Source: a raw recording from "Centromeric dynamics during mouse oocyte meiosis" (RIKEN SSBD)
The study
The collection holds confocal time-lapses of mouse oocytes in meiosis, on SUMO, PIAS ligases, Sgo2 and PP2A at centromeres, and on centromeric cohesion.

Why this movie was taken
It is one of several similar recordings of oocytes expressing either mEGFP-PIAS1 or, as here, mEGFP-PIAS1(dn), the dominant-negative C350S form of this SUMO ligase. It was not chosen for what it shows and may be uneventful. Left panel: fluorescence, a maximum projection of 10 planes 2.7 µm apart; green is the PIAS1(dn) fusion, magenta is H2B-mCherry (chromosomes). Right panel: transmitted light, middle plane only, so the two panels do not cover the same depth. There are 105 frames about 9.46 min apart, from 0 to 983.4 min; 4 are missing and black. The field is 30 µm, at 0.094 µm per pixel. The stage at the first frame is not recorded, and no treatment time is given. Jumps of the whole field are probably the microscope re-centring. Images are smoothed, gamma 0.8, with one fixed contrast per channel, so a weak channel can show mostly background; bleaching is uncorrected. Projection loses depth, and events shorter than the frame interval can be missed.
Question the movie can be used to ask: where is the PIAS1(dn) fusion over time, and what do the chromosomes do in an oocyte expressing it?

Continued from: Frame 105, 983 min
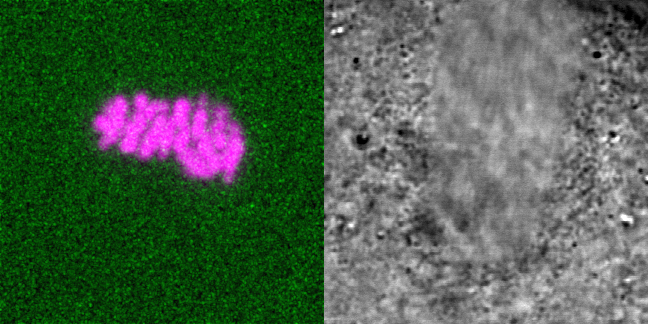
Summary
A mouse oocyte divides twice without re-forming a nucleus: microtubules align chromosomes, and regulated cohesin loss times their separation. This oocyte completed the first division and reached metaphase II. At 0 min it was in prophase I arrest, with PIAS1(dn) concentrated in its nucleus. Between 19 and 38 min the nucleolus fragmented and the nuclear fusion pool dropped about 20-fold while the cytoplasm brightened, as expected for dilution through an opened envelope. Bivalents then condensed and spread by 66–113 min. From 142 min they gathered into a probable prometaphase belt, with many strays and returns before a pole-on group of 20 bodies at 454 min, probably metaphase I. Homologs began parting by 482 min and formed two sets about 18 µm apart by 492 min, roughly 7.7 hours after breakdown. A probable polar body bulged beside the outer set; its closure was not seen, though faint chromatin beside a rounded profile at 586–596 min was probably its contents. By 511 min the field had probably re-centred on the oocyte's own set, which loosened from 558 min and formed a meiosis II band by 615–634 min. No sister sets separated by 983 min, consistent with metaphase II arrest.

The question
The movie answers this partly. PIAS1(dn) was clearly nuclear through 19 min, fell sharply at 28 min, and was diffuse and faint by 38 min. The diffuse signal then rose slowly, to about six times that level by the end. No centromeric or chromosomal enrichment was visible after breakdown (113, 293, 501 and 983 min). In two oocytes of the same collection expressing PIAS1 without the mutation, bright foci did appear on chromosomes around or after anaphase I; in two others expressing PIAS1(dn), none did. The C350S form may therefore fail to accumulate there, although a small bound pool could be hidden and centromeres are unlabelled. Chromosomes condensed, congressed, underwent anaphase I (482–501 min) and formed a meiosis II plate (634–983 min). Expression therefore did not block these steps here. Without a measure of SUMO, the movie cannot show how strongly PIAS1 was inhibited, nor whether segregation was accurate or sister cohesion normal.

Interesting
1. Diffuse PIAS1(dn) signal climbed about sixfold between 123 and 983 min and stayed even. New translation would explain the gradual part, and a similar climb occurs in three of four other oocytes of the collection; the jump at 501–511 min is more likely a change of imaged region. The rise is clear, translation moderately likely. Whole-oocyte quantification, uninjected controls and cycloheximide would test it.

2. A short body repeatedly stood off the meiosis II plate (860–955 min). It could be a dyad correcting its attachments or a prematurely separated chromatid. The excursions are fairly clear; their cause and the body's identity are not. Kinetochore labelling, faster imaging and chromosome spreads, compared with PIAS1 and uninjected oocytes, would help.

3. The creased border of a granule-poor zone persisted to 57–76 min, after the nuclear fusion pool was gone. Envelope membranes may outlast loss of the permeability barrier and exclude organelles near the young spindle. The border is moderately certain, its membrane identity less so. Lamin, ER and microtubule markers with a dextran leakage assay would test this.

